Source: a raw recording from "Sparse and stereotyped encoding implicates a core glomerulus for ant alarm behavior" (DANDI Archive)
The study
The authors image odour-evoked calcium responses across the antennal lobe, the brain's first smell centre, in living ants given alarm pheromones, general odorants or paraffin oil (negative control). They ask how alarm pheromones are represented across glomeruli and how alike this is between individuals.

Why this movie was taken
It is one of many recordings, from the unilateral alarm pheromone set, and was not chosen for what it shows. An Ooceraea biroi worker (97-104 days into adulthood) expresses GCaMP6s in olfactory sensory neurons (ObirOrco-QF2, 15xQUAS-GCaMP6s; also ie1-DsRed); their axons end in the glomeruli. 3% 6-methyl-5-hepten-2-one is given from 2.3 to 7.3 s. Right antennal lobe; up is lateral, right is anterior, though the picture may be rotated or mirrored. Left: fluorescence, dim planes brightened. Right: rise over the first two volumes, black 0% or less to white +165%; falls are not shown. Each frame is a maximum projection of 8 of 33 planes, 15 µm apart (35-140 µm deep), so depths overlap. 40 volumes, about 1.2 s apart, 0 to 47.18 s; 0.385 µm per pixel. Sideways shifts were corrected; depth drift, remaining movement and bleaching were not, and movement or drift can cause speckle, patches or bright edges at right.

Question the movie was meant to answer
Does calcium in the olfactory sensory neuron axons change around this odour pulse, and if so where, when and for how long?

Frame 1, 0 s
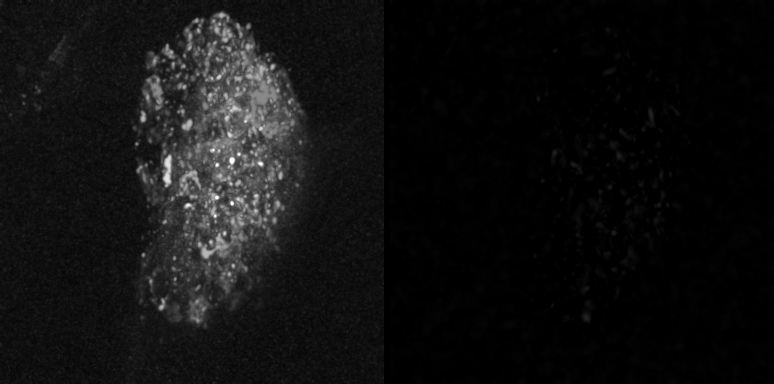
The olfactory sensory neurons of this ant are at rest, about two volumes before the odour arrives. Their cell bodies lie in the antenna, and each sends an axon to the antennal lobe, the oval body filling much of the field. From other work, neurons using the same odorant receptor converge on one or a few glomeruli, and clonal raider ants have about 500 of these (PMC11265976), so an odour's identity can be carried by which glomeruli are active. When an odorant opens receptor-Orco channels, the neuron fires, calcium enters its axon terminals and drives transmitter release onto projection neurons and local interneurons. GCaMP6s reports that presynaptic calcium, not the output of the lobe.

6-Methyl-5-hepten-2-one is an alarm pheromone of a few ant species (PMC6153775); the blend identified in this species is 4-methyl-3-heptanone and 4-methyl-3-heptanol (PMC9941220), which excites only a few glomeruli (PMC11265976). Resting fluorescence already outlines the lobe's densely packed, overlapping neuropil. It reflects indicator amount and depth as well as calcium, so the brightest puncta need not be active; some are probably indicator-rich axon swellings or autofluorescent granules. The change map is almost empty, with only faint flecks and short streaks that fit slight tissue movement better than whole glomeruli activating. Because this volume helps define the baseline, that emptiness is partly built in and cannot exclude steady spontaneous firing.

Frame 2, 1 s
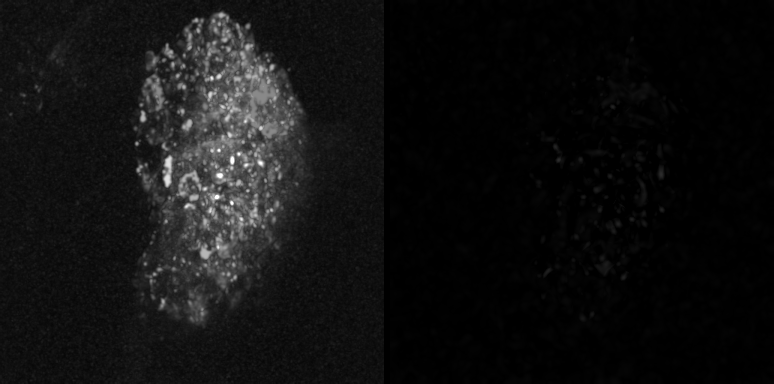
The olfactory sensory neurons are still unstimulated, about a second before the odour is due, and no glomerulus has clearly raised its axonal calcium. The lobe itself is already moving. The largest landmarks, including the elongated bright body and the arch-shaped patch of neuropil near it, are still recognisable, but small puncta between them shift, stretch, fade or appear, and one bright punctum now sits where there was little signal a volume ago. A calcium rise in a glomerulus should brighten its terminals together and leave them in place. This scattered exchange instead fits the brain sliding in depth between volumes, carrying axon swellings or granules through the imaged planes. The odour cannot be the cause, since it has not been given; muscle, haemolymph pressure or settling of the preparation are possible, and none can be seen.

The change map shows only faint flecks and two weak, diffuse patches. It understates the movement, because this is the second baseline volume and the two positions are averaged into the reference.

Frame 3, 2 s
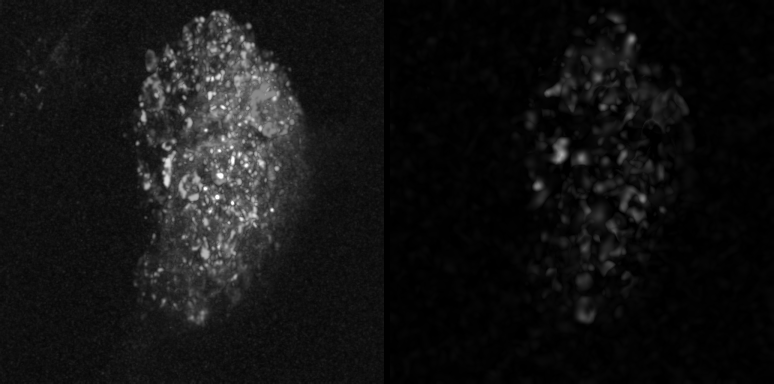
The odour has only just been switched on, and the lobe has changed in many places at once, because the tissue has finished a slide in depth that began before the odour. The elongated bright body breaks into a ragged outline, the arch-shaped neuropil closes toward a ring, and other puncta swap places. The lobe now matches the resting, unstimulated lobe seen in a repeat trial on this same ant more closely than it matches its own first volume, ring included, so this pattern needs no sensory activity. The air valve or a flinch could have added a final push, but neither can be seen here.

The change map shows weak, irregular patches along the whole lobe, many edge-like. The strongest, nearly 80%, lies beside the altered elongated body, where displacement alone could create it. It is also too early for an odour response: when this ant was given 4-methyl-3-heptanone on the same schedule, its responding glomerulus began to brighten only at about 6 s. From here on, the baseline belongs to a different depth, so a rise present already at this moment should be discounted and only later growth weighed as possible calcium.

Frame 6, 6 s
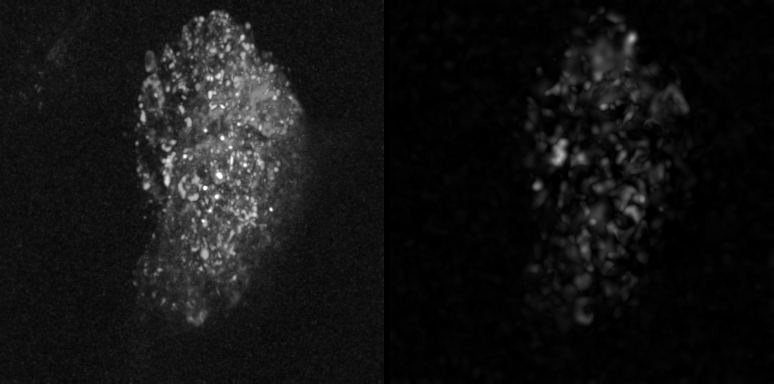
The lobe has stayed in the position it reached around odour onset, and no glomerulus fills with calcium during most of the pulse. The strongest patches, including the one beside the elongated bright body, keep almost the same shape and brightness. They were there almost as soon as the odour was switched on, with little time for delivery, receptor activation and GCaMP6s to respond, so a lasting displacement explains them better. Persistence alone therefore cannot separate calcium from movement.

The smooth, broad patch near the lateral end does not build gradually: it steps up between 5 and 6 s, from about 20% to 30%, while many small, curved or edge-like patches strengthen with it across the lobe and the elongated body fragments further. That shared step suggests another small movement. One of the largest local gains is a narrow streak just medial to the centre of the anterior side, inside the glomerulus that responds strongly to 4-methyl-3-heptanone in this ant. Here only the streak rises and the glomerulus as a whole grows no brighter, so it is a weak candidate for sensory calcium. Any response so far is weak, late or hidden by movement.

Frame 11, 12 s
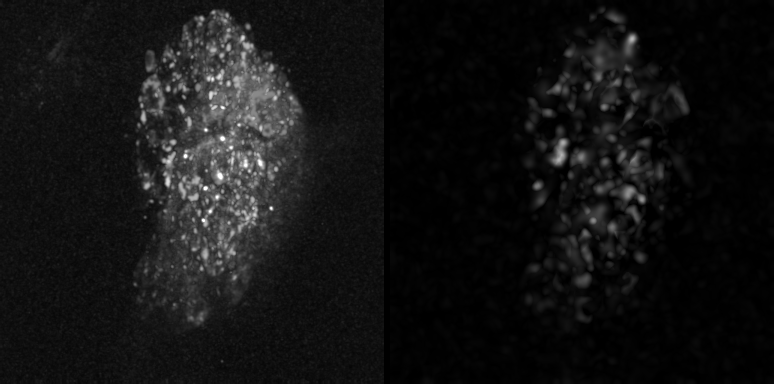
One glomerulus in the central lobe, nearer the anterior side, may be starting to take up calcium into its sensory axon terminals as the odour is switched off at 7.3 s. Its lateral part climbs steadily, from about 20% at 6 s to about 50% at 12 s, while the patch beside the elongated body and most older patches stay level. Steady growth at one site is hard to get from a shift of the whole lobe. In a repeat trial on this ant, a ring-shaped glomerulus at the same site also starts to brighten at 8-10 s, which favours a slow odour response, though local movement in depth is still possible here.

No glomerulus shows a clear off-response. The long-standing patches keep their strength almost five seconds after the pulse, but that alone does not show they are displacement: in this ant the response to 4-methyl-3-heptanone also stays near its peak this long. Their appearance before any odour response was due is the better evidence. The streak that rose during the pulse fades somewhat, and the broad lateral patch merely persists. The patch at the anterior edge narrows toward a wedge-like rim, more like a shifting tissue boundary.

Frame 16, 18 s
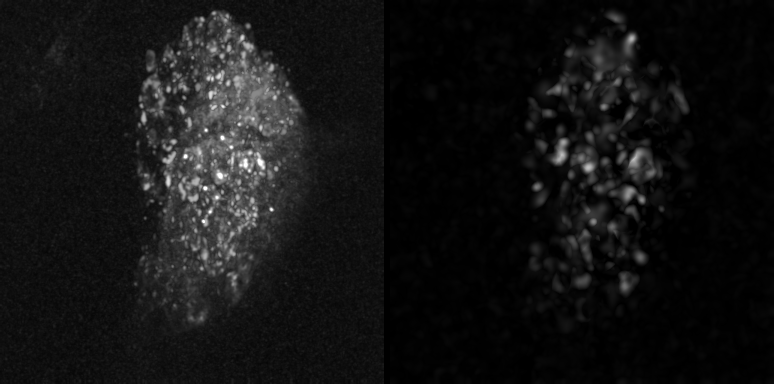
The glomerulus on the anterior side of the central lobe now clearly takes up calcium into its sensory axon terminals, the most convincing activity so far. It had been climbing slowly since about the end of the pulse; between 13 and 16 s it steepens, filling a uneven patch about 10 µm across, and by 17-18 s it has levelled off. The puncta inside it brighten in place, while the patch beside the elongated body and the other long-standing patches barely change. In a repeat trial on this ant, and in four-odour-trial comparisons with three other ants given this odour, a glomerulus in the matching place also brightens late, at about 7-17 s, often as a ring; in this ant it stays almost unchanged after 4-methyl-3-heptanone. A slow, odour-linked response is therefore more likely than chance firing. Why it is so late is a guess: lingering odour, or receptors that are slowly recruited at this dose.

A second, more posterior patch in the central lobe behaves differently: it jumps within one volume at about 15 s, peaks around 17 s and dims slightly. It has no counterpart in the repeat, so spontaneous firing or local movement in depth fits it better. A third patch toward the medial end brightens at 18 s, too recently to judge.

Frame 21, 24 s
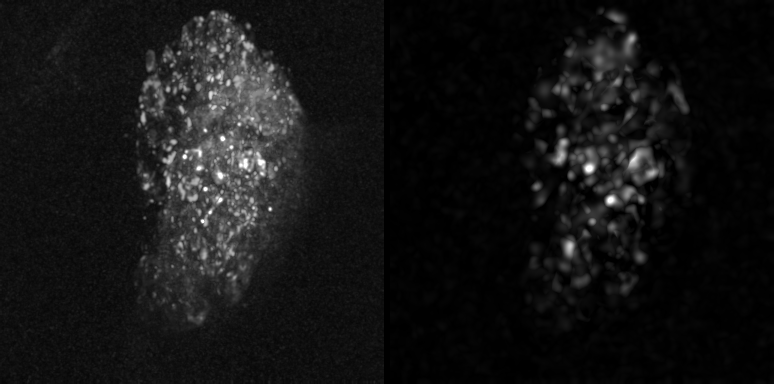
The anterior glomerulus keeps gaining calcium in its sensory terminals, more slowly than before, and smaller sites brighten one after another, each on its own schedule, 13-17 s after the odour ended. The posterior of the two central patches develops a compact hot spot at 21 s, which dims slightly and brightens again by 24 s. A more medial patch emerges at 21 s and strengthens, while another spot, just medial to the central pair, builds from 22 s and jumps at 24 s. Meanwhile the long-standing patch beside the elongated body and the broad lateral patch hardly change, so a shift of the whole lobe is a poor explanation.

The medial-end patch that brightened at 18 s fades over the next few seconds, so it was brief. The staggered small spots need separate thought from the glomerulus: each is only about 4-5 µm across, less than half its width, and the two central ones have no counterpart in a repeat trial on this ant. They could be bursts in single axon groups, or bright granules or swellings moving locally in depth.

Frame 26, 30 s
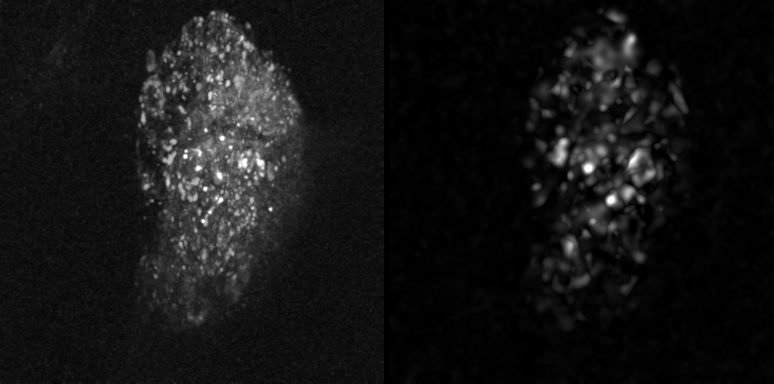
The sensory terminals of the anterior glomerulus hold their calcium at a plateau, about 65-70% above the starting level, more than 22 s after the odour ended. Such a long signal is plausible here: in this ant the glomerulus that responds to 4-methyl-3-heptanone is still at about half its peak 20 s after that pulse, and in flies some receptor-neuron axons also keep raised calcium after odour offset (PMC5960692). Continued firing, lingering odour or slow calcium clearance could sustain it; the movie cannot tell which.

The compact spot in the posterior central patch and the one just medial to the pair also stay almost equally strong, although both reach the top of the display scale, which hides small changes. For such small spots, bright granules settled at a new depth remain a good alternative. The more medial patch that rose from 21 s dims slowly from about 27 s, as terminals clearing calcium might. A smooth, broader patch beside the medial spot strengthens a little, as do its neighbour on the anterior side and a small patch between the central pair; gains this small could come from slow depth drift.

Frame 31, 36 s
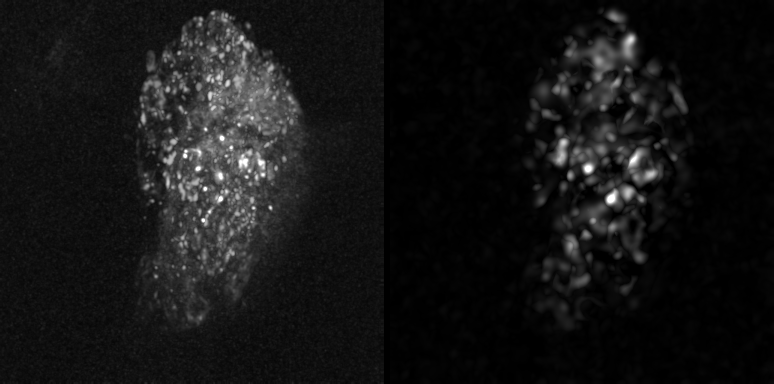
The sensory terminals of the anterior glomerulus remain on their calcium plateau, keeping the uneven, partly hollow shape, and no new glomerulus clearly switches on. The ring-like form fits a glomerulus whose sensory axons end mainly in its rim, and glomeruli at the matching place in other ants given this odour are also ring-shaped, which supports a real structure rather than a moved edge. Its calcium has now outlasted the odour by almost 29 s.

The smaller sites are less certain. The spot medial to the central pair stays near its maximum, now about 12 s after its jump, while its neighbour on the anterior side gains and the posterior central spot dims very slightly. The medial patch that rose at 21 s continues its slow decline. Slow change does not by itself exclude calcium, since a clear odour response in this ant also takes tens of seconds to fade, but granules that have settled at a new depth would give the same plateau. At the medial end, a ring-like outline becomes clearer in the fluorescence with only weak rises in the map, probably neuropil drifting into the imaged planes.

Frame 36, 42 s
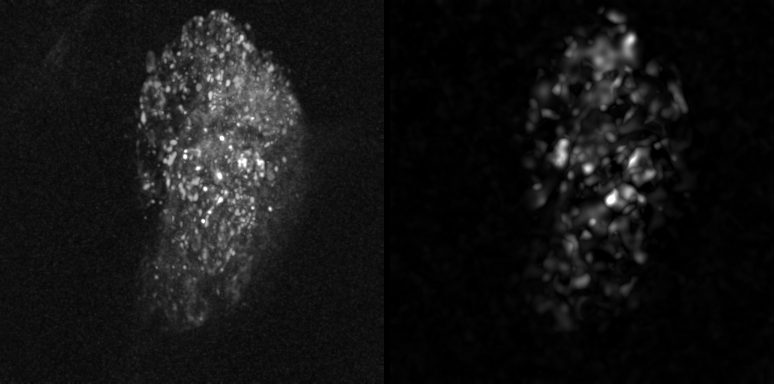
The sensory terminals of the anterior glomerulus lose some of their signal, from about 68% at 36 s to 54-56% by 40-42 s, but part of this loss is probably movement. At 37-39 s the lobe slips a little way back toward its earlier depth, and many unrelated patches dip in the same volumes, including the posterior central spot, the long-standing patch beside the elongated body and a patch at the lateral end. The stepwise dimming of the posterior central spot is therefore not good evidence of neurons falling silent. The glomerulus weakens most in its medial part and keeps its hollow outline, so a slow recovery of calcium may be mixed in; bleaching could add to it.

The spot medial to the central pair stays near its maximum. The patch beside the elongated body, present since about 2 s, recovers from the dip and strengthens from 40 s to about 42 s, which fits tissue moving through the planes. The medial patch that rose at 21 s keeps fading smoothly. At the medial end, the ring-like outline is less distinct by 41-42 s, again as movement would produce.

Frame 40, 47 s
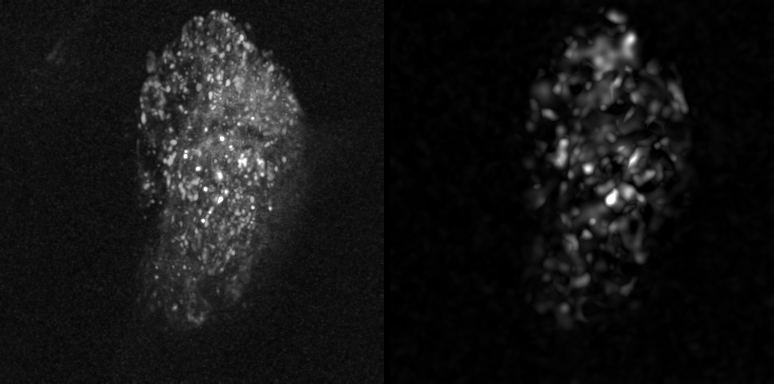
The sensory axons of one glomerulus, on the anterior side of the central lobe, end the recording with raised calcium, almost 40 s after the odour ended. It holds at roughly 50-55% in these last five seconds, and no new glomerulus switches on. The patch beside the elongated body, which had strengthened at 40-42 s, dims again by 46-47 s, so its swings look like tissue moving in depth. The spot medial to the central pair remains at its maximum, about 23 s after its jump; sustained firing or a bright granule held at a new depth would both do this. The broad lateral patch is now stronger than during the pulse, having crept up over the recording, which suits slow drift better than a response to the pulse.

Taken together, the early lobe-wide change is displacement that began before the odour, while the anterior glomerulus is probably a slow, lasting response to 6-methyl-5-hepten-2-one: the matching glomerulus rises late in a repeat trial and in other ants given this odour, and hardly in this ant after 4-methyl-3-heptanone. The small spots remain unproven. A paraffin oil trial in this ant is still needed.

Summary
Olfactory sensory neurons carry odour information from the antenna to the glomeruli of the antennal lobe. When they fire, calcium enters their axon terminals, triggers transmitter release and brightens GCaMP6s. The unstimulated lobe is already sliding in depth at 0-1 s. By about 2 s, as the odour begins, the elongated bright body and the neighbouring neuropil have changed shape and edge-like rises appear along the whole lobe; most last to the end, and displacement explains them best. From about the end of the pulse, one glomerulus about 10 µm wide, on the anterior side of the central lobe, brightens slowly, then steeply at 13-16 s. It reaches a plateau of 65-70% at 24-36 s, weakens to about 55% by 40 s, partly as the lobe slips back in depth, and is still raised at 47 s. Smaller spots jump at 15 s and at 21-24 s on separate schedules; one fades slowly, another stays at its maximum. These could be activity in a few axon groups, or bright granules settling at new depths.

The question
Probably yes, in one glomerulus. Its sensory axon calcium starts to climb at about 7-8 s, rises most steeply at 13-16 s and is still up at 47 s. On this movie alone the delay would leave doubt, but a glomerulus in the matching place also brightens late, at about 7-17 s, in a repeat trial on this ant and in three other ants given this odour, and hardly at all in this ant after 4-methyl-3-heptanone. No paraffin oil trial was compared. The lobe-wide change at 1-2 s is not a response: it starts before the odour and reaches a pattern this ant shows at rest in the repeat. The lateral patch steps up with the whole map at 6 s and then creeps, so it is a weak candidate. A weak, brief or inhibitory response elsewhere could be missed, since the map hides falls and overlaps depths.

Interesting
1. The anterior glomerulus responds slowly and outlasts a five-second pulse by almost 40 s. Its neurons might keep firing to lingering odour, or clear calcium slowly, perhaps holding the ant alert after the alarm has passed. Confidence in calcium is fairly high; its link to the odour is moderate to high, and the mechanism is a guess. Paraffin oil trials, pulses of different lengths and measurement of the odour at the antenna would test this.

2. The lobe slides in depth from the first volumes, before the odour, and shifts similarly early in this ant's other trials. The ant's own movement, haemolymph pressure or settling of the preparation could cause it, with the air valve perhaps adding to it. I am confident of the displacement, not of its cause. Longer baselines, blank air pulses and filming the antennae and mouthparts would help.

3. Bright puncta fill the lobe even at rest, and the late small spots are only 4-5 µm across. Some are probably indicator-rich axon swellings, others autofluorescent granules, perhaps accumulated by about 100 days of adulthood. Confidence is low. Imaging indicator-free siblings and younger ants, with presynaptic staining, would show which puncta can report activity.

